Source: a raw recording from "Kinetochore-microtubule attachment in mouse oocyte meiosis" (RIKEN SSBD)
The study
The authors examine how the stability of kinetochore-microtubule attachments is regulated in space and time during meiosis I in mouse oocytes, including the roles of Aurora B/C kinase, Cdk1 and PP2A-B56 phosphatase.

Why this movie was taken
It is one of a set of oocytes expressing mNeonGreen-Nsl1 (Nsl1 is a kinetochore protein), PP2A-B56ε-mNeonGreen, or the fusion of both, PP2A-B56ε-mNeonGreen-Nsl1, so that the conditions can be compared. Which one this oocyte had is not recorded. Left panel: confocal fluorescence, maximum projection of 17 planes 1.5 µm apart; green is the mNeonGreen fusion, magenta is H2B-mCherry (chromosomes). Right panel: transmitted light, middle plane only. 150 frames about 5 min apart, 0 to 744.5 min; the stage at the first frame is not recorded. 0.068 µm per pixel, field about 30 µm. Smoothed, gamma 0.8, fixed contrast per channel for this movie alone, so a weak channel may show mostly background; bleaching is uncorrected. Two frames are missing (black). Jumps of the whole field are probably microscope re-centring. The recording was not selected for what it shows and may be uneventful.

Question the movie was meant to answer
Where is the green fusion relative to the chromosomes over time, and how do the chromosomes behave?

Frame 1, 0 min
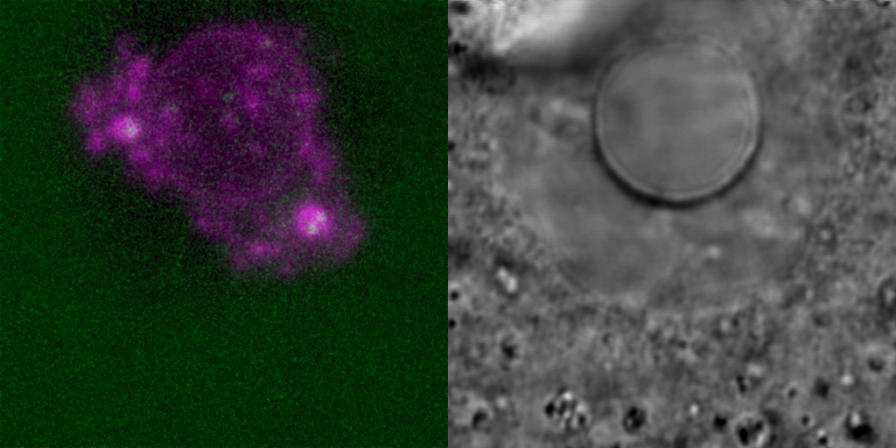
This is a mouse oocyte still in prophase I arrest, with its nucleus, the germinal vesicle, intact. In transmitted light, the smooth nucleoplasm and one large spherical nucleolus, about 11 µm across, stand out from the granular cytoplasm. H2B-mCherry shows uncondensed chromatin wrapped around the nucleolus and extending to either side, with two intense foci that are probably chromocentres, where pericentromeric heterochromatin clusters. The wrapping resembles the surrounded-nucleolus state typical of fully grown, meiotically competent oocytes, although a projection cannot prove a complete shell.

The mNeonGreen fusion is mostly faint and diffuse, apparently weaker in the nucleus than in the cytoplasm. Small specks coincide with the bright chromatin foci and may be clustered centromeres, but the signal is close to noise.

In mouse oocytes generally, rising Cdk1 activity breaks down the nuclear envelope, chromosomes condense into bivalents, and a spindle assembles without centrosomes. Over hours, kinetochores gain stable microtubule attachments before homologues separate and a polar body forms. Aurora B/C phosphorylation destabilises attachments, and PP2A-B56 opposes it. Fusing B56ε to Nsl1, in the Mis12 complex, should hold phosphatase at kinetochores and test whether early stabilisation disrupts alignment or segregation; this oocyte's construct is unknown.

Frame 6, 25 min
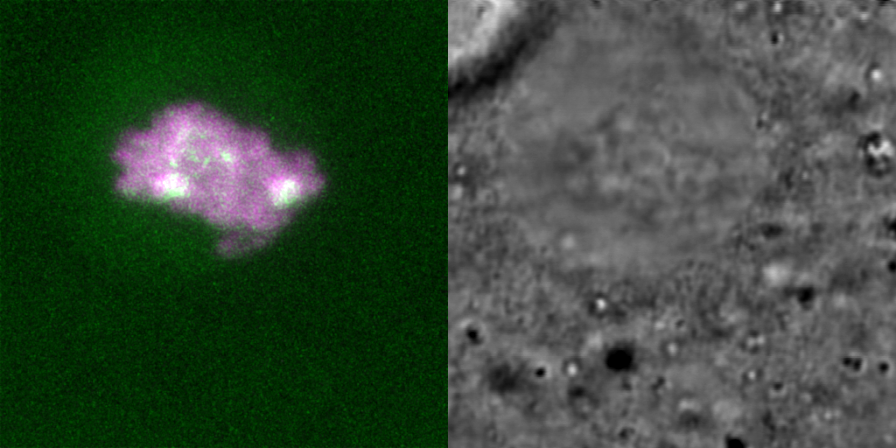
The oocyte has undergone germinal vesicle breakdown and entered meiosis I, so it was probably already leaving arrest at the first frame. While the nucleus is still intact, the mNeonGreen fusion brightens from 5 to 15 min as discrete foci on the chromocentres and around the nucleolus. The early specks therefore look like real centromeres, now probably building kinetochores. These foci suit an Nsl1-containing fusion, but B56ε alone can also reach centromeres.

By 20 min the nuclear region no longer excludes the fusion, which suggests that the envelope has become permeable, although the nucleolus is still there. By 25 min the nucleolus and nuclear outline are gone, leaving a granule-poor zone with raised diffuse fusion. H2B-mCherry chromatin has collapsed from about 20 to 14 µm across, probably through condensation and loss of its nucleolar and envelope anchors. The fusion also overlaps the whole chromatin mass, by binding or bleed-through. Individual bivalents are not yet resolved.

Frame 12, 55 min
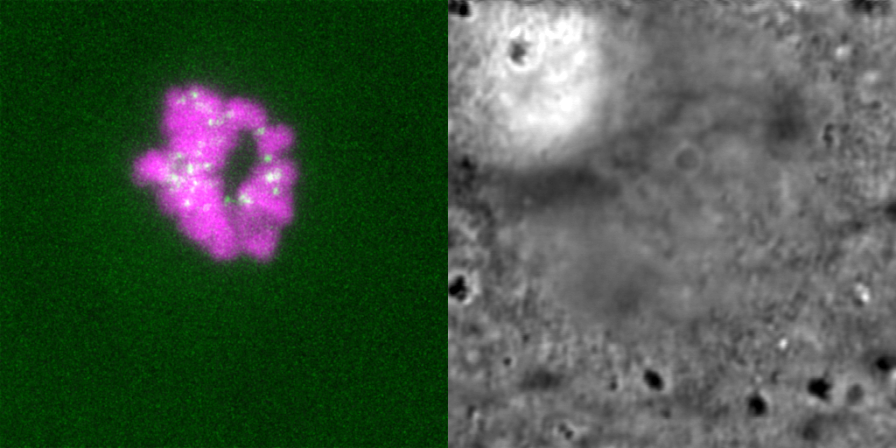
The chromosomes are now condensing into separate bodies, and the clustered centromeres are dispersing with them. The mNeonGreen fusion stays in a few large clusters until about 40 min, then resolves into many small foci spread through the mass by 50–55 min, as expected if chromocentres come apart and each bivalent carries its own kinetochores. H2B-mCherry brightens, and the mass becomes lobed and shrinks to about 11–12 µm.

From about 45 min the chromosomes also part around a gap, roughly 2 by 5 µm by 55 min, with foci along its rim. In mouse oocytes, growing microtubules push chromosomes outward into a belt around the early spindle; that may be starting here, but microtubules are unlabelled.

The fusion's diffuse chromatin overlap is still strong at 30 min and falls to a low level by 35 min, while H2B-mCherry keeps brightening. Bleed-through now looks unlikely; brief chromatin binding or local enrichment after envelope breakdown fits better. Persistent foci suit an Nsl1-containing fusion without proving it.

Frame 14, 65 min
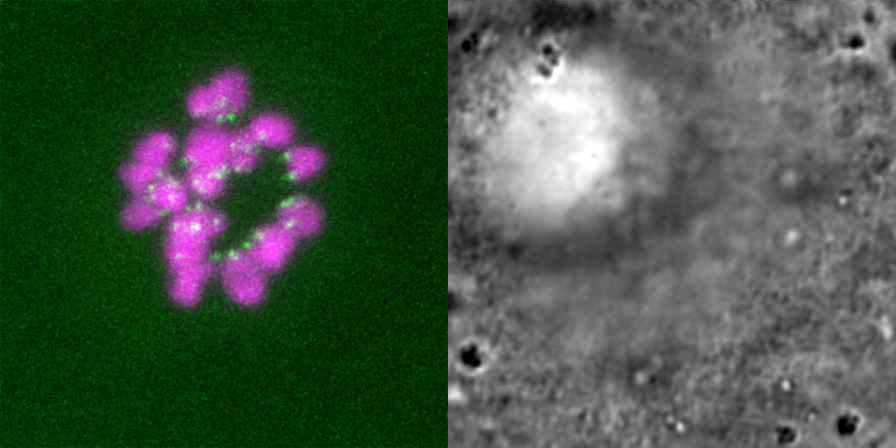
The chromosomes are opening out into a ring with their kinetochores turned inward, the arrangement expected of a prometaphase belt forming around the early spindle. Between 55 and 65 min the set spreads from about 11–12 µm to 14–16 µm across, and the central gap widens to roughly 4 by 7 µm. Because the gap stays empty in a full projection, this is an open ring or tube and not a closed shell.

The mNeonGreen foci increasingly line the gap, some just beyond the H2B-mCherry edge, while arms point outward. Simple swelling would not orient chromosomes this way. More likely, microtubules inside the gap hold kinetochores while pushing arms outward. In mouse oocytes, most such early attachments are lateral and unstable.

Many chromosomes now stand apart, some with two or more foci, although overlap prevents counting all 20 bivalents. A second, smaller group of foci faces inward among the left-hand chromosomes, so the belt is probably still irregular.

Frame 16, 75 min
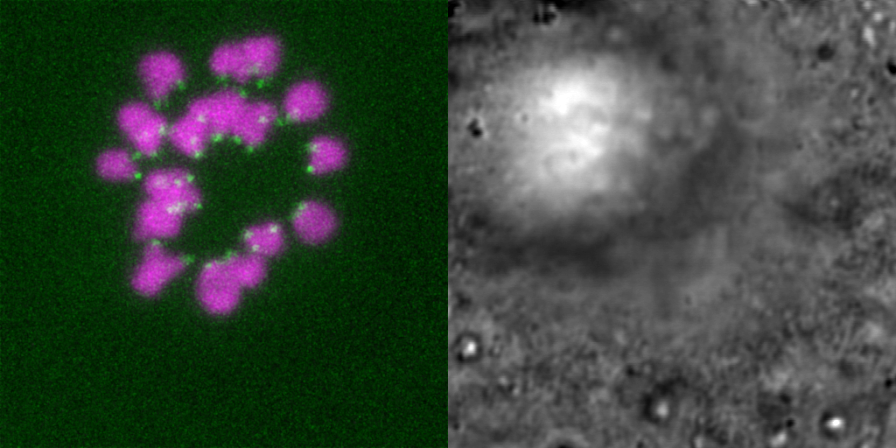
The chromosomes keep moving outward as the prometaphase belt enlarges, and their kinetochores stay on the inner side. From 65 to 75 min the set widens steadily from 14–16 to about 17–19 µm, and the open centre grows to roughly 7–8 µm each way. Bivalents that were touching now stand apart, so the ring is being stretched. The force is probably microtubule growth within the unlabelled early spindle, perhaps with chromokinesins pushing on the arms.

Several bivalents carry two mNeonGreen foci 1.5–2.5 µm apart along their inner edge, and some taper toward these foci. That suggests that both homologues' kinetochores are engaged with microtubules while the arms are pushed away. It does not show stable end-on attachment or biorientation.

The upper and left chromosomes form two tiers, both with inward-facing foci. This is more likely a belt seen tilted, or chromosomes at different depths, than the separate second group I suggested at 65 min.

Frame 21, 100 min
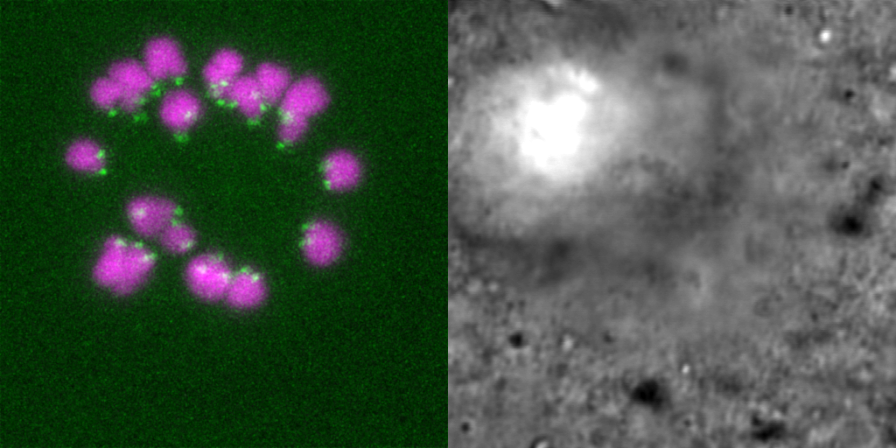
The prometaphase belt is reaching its full size, and the chromosomes are now being sorted within it. The set widens along one axis from about 17 to 20 µm by 85–90 min and then stops, while the other axis stays near 19 µm. Outward pushing is probably now balanced by microtubule attachment or by resistance around the spindle.

Sorting continues after growth stops. The inner tier on the upper side moves outward and merges into one arc, and the lower-left bivalents regroup. The two-tier arrangement was therefore at least partly immature packing, not just tilt. Clearing of the centre could also reflect the belt turning more face-on.

The mNeonGreen foci stay on the inner edges, some on tapered tips just beyond the H2B-mCherry, suggesting that microtubules tug on kinetochores while arms are held out. The side bivalents keep their paired foci next to each other along the rim, with no clear sign of homologous kinetochores being pulled to opposite poles.

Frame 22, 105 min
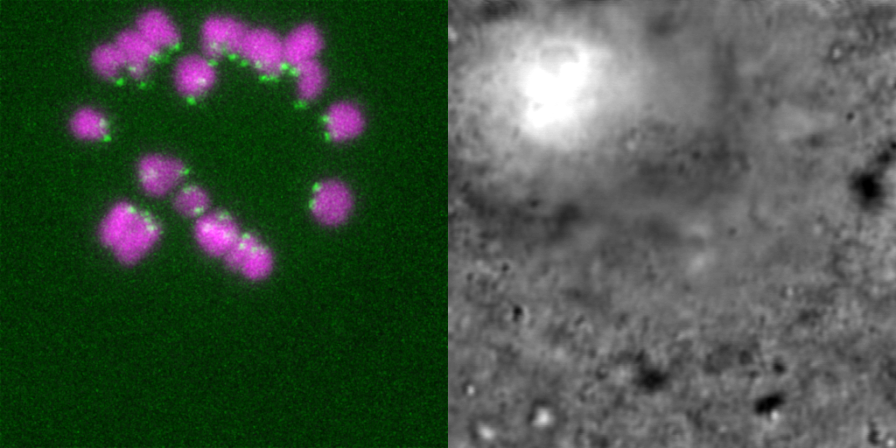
The belt holds its size while individual bivalents are still being repositioned within it. The set stays about 20 by 18–19 µm, supporting the idea that outward expansion has reached a limit. The whole set shifts together with the cytoplasm in transmitted light, so that displacement is probably re-centring or drift rather than spindle migration.

Relative to their neighbours, the upper-right bivalents move outward by up to about 1 µm and pack into a more continuous arc. At the lower left, a small bivalent separates from one neighbour and closes on the next, forming a line. Neighbours moving in different directions suggests locally acting forces, probably from lateral microtubule contacts and pushing on the arms.

The mNeonGreen foci still line the inner rim. On the right-hand bivalents, paired foci remain about 1 µm apart with no obvious stretching. The small bivalent shows foci near its two ends, about 1.3 µm apart, but a single projected view cannot establish biorientation.

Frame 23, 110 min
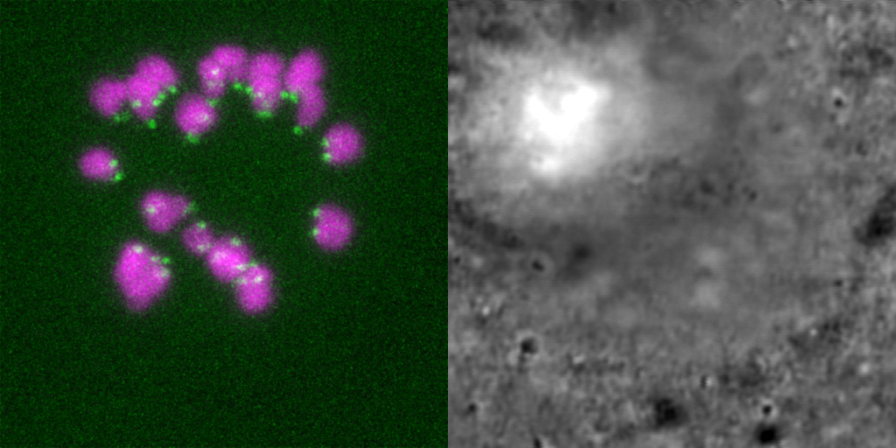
The belt keeps its overall size, about 19–20 by 18–19 µm, while its bivalents swivel in place. The whole set again moves with the cytoplasm, so most displacement is re-centring or drift. Beyond that, the left side lags slightly behind the right, consistent with a turn of a few degrees or a small tilt.

The clearest change is in the upper-right arc. Its packed bivalents separate into radially elongated bodies, with mNeonGreen foci at or just beyond their inner tips. This weakens my 105 min suggestion that they were settling into a continuous arc. Probably microtubules hold the kinetochores while the arms are pushed outward, though rotation in depth could also change these outlines.

At the lower left, the small bivalent turns by roughly 30° and touches its neighbour, but its two foci stay about 1.5 µm apart. The right-hand pairs also remain about 1–1.3 µm apart. Reorientation without clear stretching suggests changing, probably lateral attachments rather than established biorientation.

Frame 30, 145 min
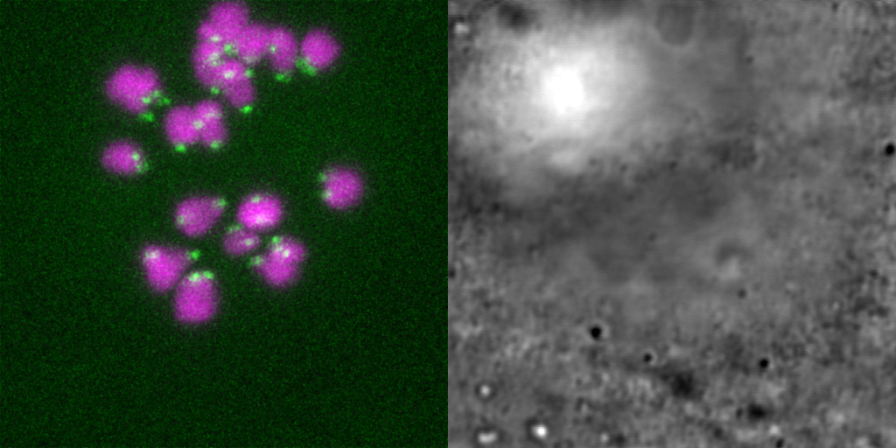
The belt is losing its roundness and its chromosomes are regrouping, so the spindle beneath is probably changing shape. The set lengthens gradually from about 18 to at least 22 µm along one axis, while narrowing from about 19 to 18 µm across. Most bivalents now form upper and lower groups, linked by one or two at the sides. Tilting a flat ring could explain the narrowing but not the lengthening, so my view that expansion had reached its limit needs revising.

Within each group, bivalents slide and swivel. One leaves the upper-left cluster at about 135 min and pairs with the inner bivalent, while the lower bivalents open from a line into a rosette with most mNeonGreen foci facing its middle. Kinetochores thus probably gather on local microtubule bundles.

Two lower-left bivalents have foci near opposite ends, now nearly 3 µm apart, and one has a tapered tip. That hints at tension across them. The right-hand pair remains about 1.3 µm apart, so any biorientation is not shared by all. No metaphase plate has formed.

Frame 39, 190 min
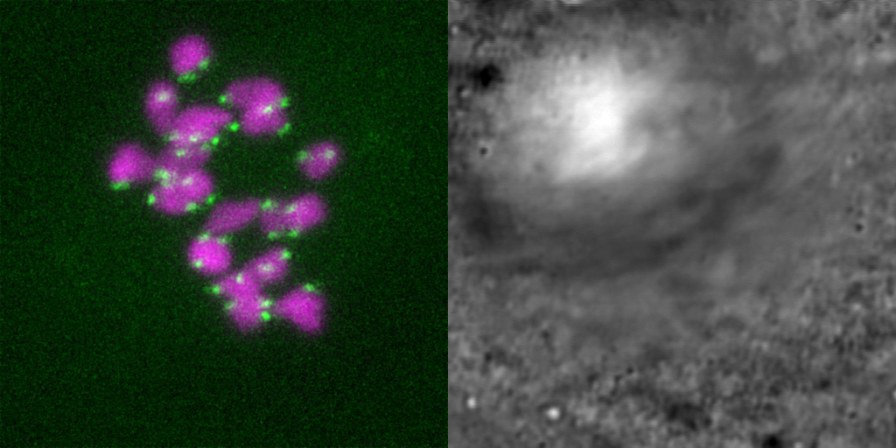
The oocyte is dismantling its prometaphase belt and drawing bivalents toward the spindle's middle, probably as the spindle becomes bipolar. From 150 to 170 min the upper group chains downward and meets the lower one, forming an irregular band about 20 µm long with lone bivalents on either side. By 190 min the outlying right side has closed in, although crossings at 180–190 min make identities uncertain. Congression is uneven: gaps remain and there is no tight plate.

Some bivalents now appear stretched. The tapered lower-left bivalent's mNeonGreen foci separate from about 3 to 4 µm by 170 min, and a central bivalent reaches a similar span at 180 min. Both long axes lie across the band, roughly along oblique streaks in the granule-poor zone that may be spindle fibres. This strengthens my suggestion of tension and probable biorientation, but does not prove stable attachment. Other bivalents keep both foci on one side, so attachments are probably maturing asynchronously.

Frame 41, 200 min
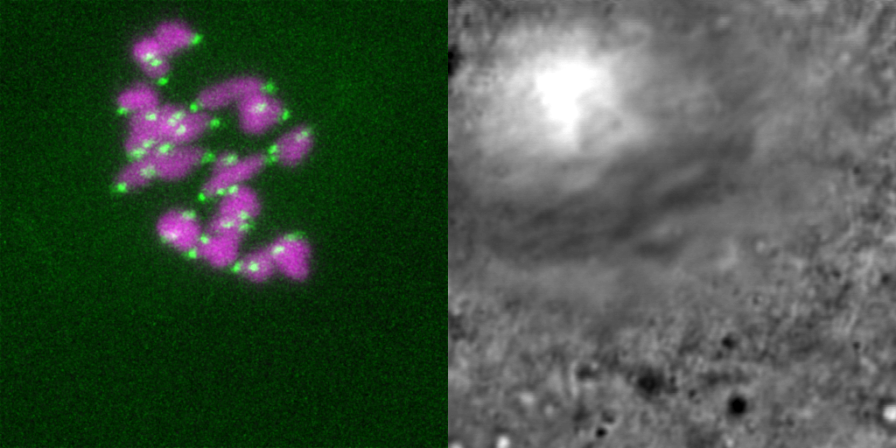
The oocyte is pulling its bivalents into a tighter band, and more of them now look bioriented on a shared spindle axis. The set contracts from about 20 by 16 µm to 18 by 14 µm within 10 min, and the outlying right-hand bivalent closes in on the central one.

The uppermost bivalent of the right-hand pair stretches progressively, its mNeonGreen foci separating from about 4 to 5 µm. The central bivalent tapers at both ends and spans about 5 µm, although a neighbour's focus overlaps one tip. Several elongated bivalents now lie nearly parallel, along the streaks of the granule-poor zone. This shared direction is harder to explain by local swivelling, so homologous kinetochores are probably being pulled toward opposite poles while chiasmata resist.

The lower bivalents remain compact and differently oriented, and two bivalents lag at the upper end. Biorientation is therefore still asynchronous, and no tight metaphase plate exists. This stretching, about 3 h after envelope breakdown, fits normal spindle bipolarisation and does not identify the construct.

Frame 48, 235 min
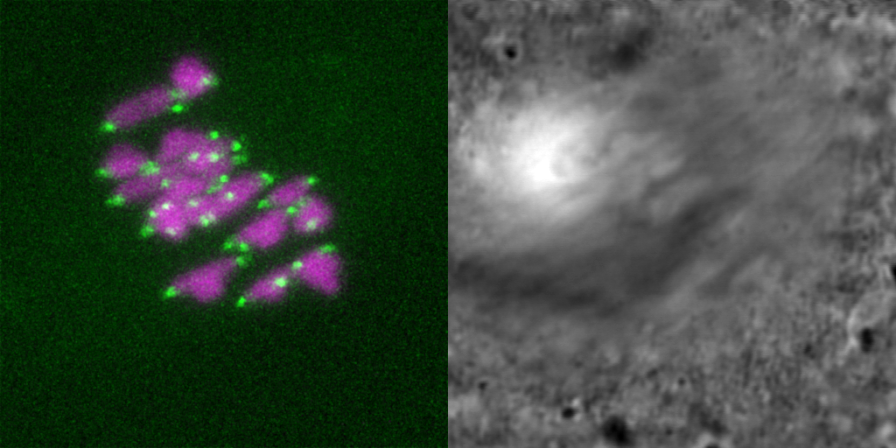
The oocyte now has most bivalents aligned along one shared spindle axis, so biorientation has spread through much of the set. The lower cluster, still compact and disordered at 200 min, unpacks by 210–220 min into elongated bodies parallel to those above. An outlying bivalent on the right also rejoins the band by about 220 min. Many bivalents now taper to mNeonGreen foci at opposite ends, 4–5 µm apart, as expected if homologous kinetochores are pulled toward opposite poles while chiasmata resist.

The kinetochores have probably also been loading more fusion through prometaphase: their foci are roughly 1.5–1.6 times as bright as at 100 min, and the rise now levels off. Bleaching would only hide such a gain.

Streaks in the granule-poor zone become clearer and run roughly parallel to the bivalents, supporting a bipolar array of unlabelled microtubules.

Orientation has improved more than congression. The band remains about 19 by 12 µm, with bivalents lying end to end in several rows, and two still stand apart at its upper end. Rounder bodies may be poorly stretched or seen obliquely. The spindle is therefore probably in late prometaphase: homologues remain joined, and no tight plate has formed.

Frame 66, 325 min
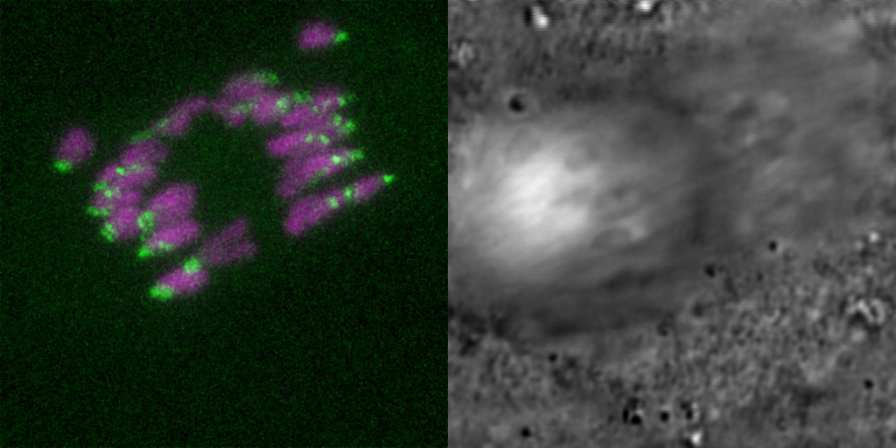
The oocyte has entered anaphase I and is pulling its homologous chromosomes apart. Until 310 min, the stray bivalents mostly rejoin and the band tightens from about 19 by 12 to 16 by 8 µm, an uneven metaphase plate with mNeonGreen foci lining both faces. The uppermost bivalent never fully aligns. Plate formation thus takes over an hour, but by 325 min two sets lie about 12 µm apart, with kinetochores leading poleward and arms trailing. Probably APC/C activation has freed separase to cleave arm cohesin, resolving the chiasmata.

Segregation is uneven. Two lone chromosomes lie beyond the main sets, possibly homologues of the unaligned bivalent. A stretched chromatin strand joins the sets at the upper edge, and fainter chromatin trails below; these may be laggards still in transit.

Anaphase starts about 5 h after envelope breakdown, earlier than is typical for mouse oocytes. Prematurely stable attachments could explain this and the misalignment, but so could strain or checkpoint differences, so the construct remains unknown.

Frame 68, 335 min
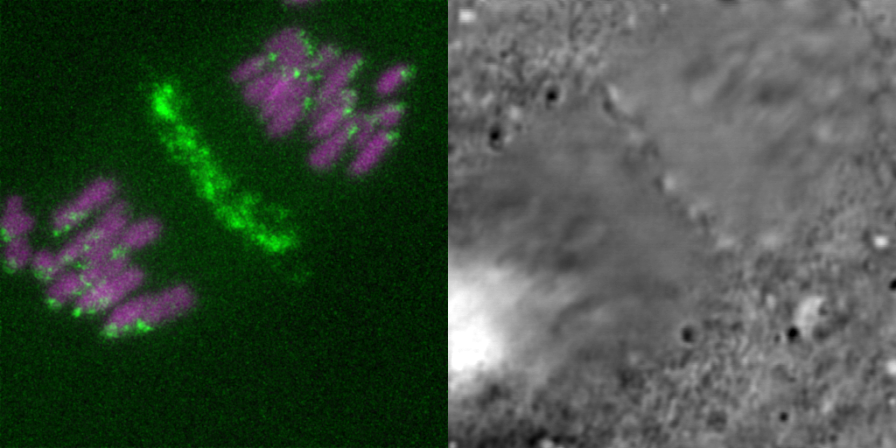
The oocyte is carrying anaphase I onward and assembling a spindle midzone, where much of the mNeonGreen fusion now gathers. The homologue sets move from about 12 µm apart to 16 µm by 330 min and 18 µm by 335 min, probably as interpolar microtubules elongate the spindle. The stretched strand recoils into one set and the trailing chromatin follows the other, so neither becomes a lasting bridge.

The fusion first appears as scattered patches midway between the sets, then becomes a dense band about 14 µm long. Foci persist on the chromosomes but dim, consistent with some fusion leaving kinetochores. A row of granules crosses the same plane, perhaps compacted midzone material or early furrow membrane.

In somatic cells, PP2A-B56 is thought to shift in anaphase from BubR1 at kinetochores to KIF4A in the central spindle (PMC12357305), whereas Nsl1 alone is not expected there. This shifts the evidence toward a B56ε-containing fusion, correcting my earlier lean toward Nsl1 alone being sufficient; B56ε and B56ε-Nsl1 remain indistinguishable.

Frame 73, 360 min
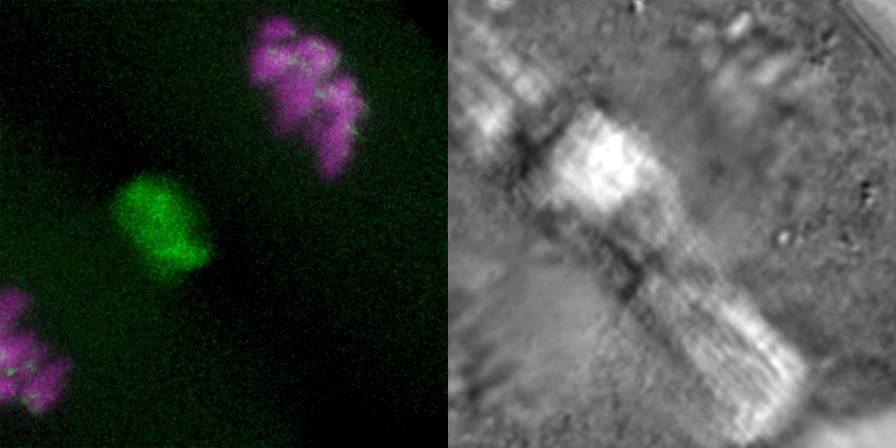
The oocyte is completing meiosis I by cytokinesis, probably extruding its first polar body, with a contractile actomyosin ring (unlabelled) squeezing the spindle midzone. By 345 min, clefts lacking the fusion's cytoplasmic background open at both ends of the midzone, and transmitted light shows a boundary along the same plane. The mNeonGreen band shortens throughout, from about 14 µm at 335 min to 12.5 µm at 345 min and 10 µm at 355 min, while thickening and losing its fibrous texture. It then compacts faster, to about 7 by 4–5 µm by 360 min, with dark gaps on both sides, so midzone microtubules are probably being bundled toward a midbody. Complete abscission is not shown.

The row of granules sharpened at 340 min, before clefts were visible, which favours midzone material over furrow membrane.

The homologue sets separate from about 18 to at least 25 µm, and no chromatin remains in the cleavage plane. Chromosomes merge into compact masses by 360 min and kinetochore foci fade, consistent with falling Cdk1 activity and fusion leaving kinetochores. Strong midzone retention still favours a B56ε-containing fusion.

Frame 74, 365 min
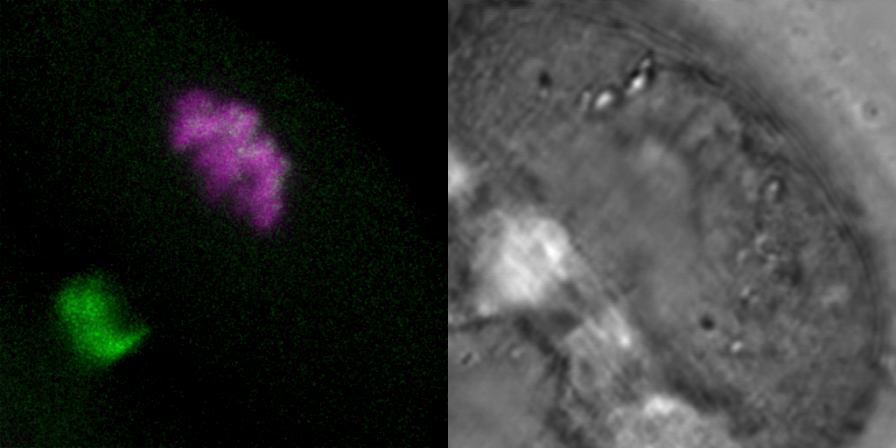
The oocyte is nearing the end of cytokinesis, with the two cells still joined at a compact midbody-like structure. The midzone mNeonGreen fusion tightens slightly and becomes a crescent about 6 by 4 µm with a pointed tip, as expected if the contractile ring is still compressing the microtubule bundle. It also moves about 2–3 µm sideways relative to the upper chromosomes, mainly along the cleavage plane, so furrow ingression is probably asymmetric or the cells are shifting against each other.

In transmitted light, the cleft now looks like a gap with a curved cell edge on its far side. The upper cell's outer margin has come into view with field re-centring; this cell is only about 16 µm deep but over 30 µm wide. Its shallow cap shape suggests the first polar body, perhaps a large one, in which case the chromosomes now being followed are the extruded set.

These homologues change little, but their kinetochore foci fade further. The other set has left the field with re-centring, so its loss is not biological. Abscission remains unproven.

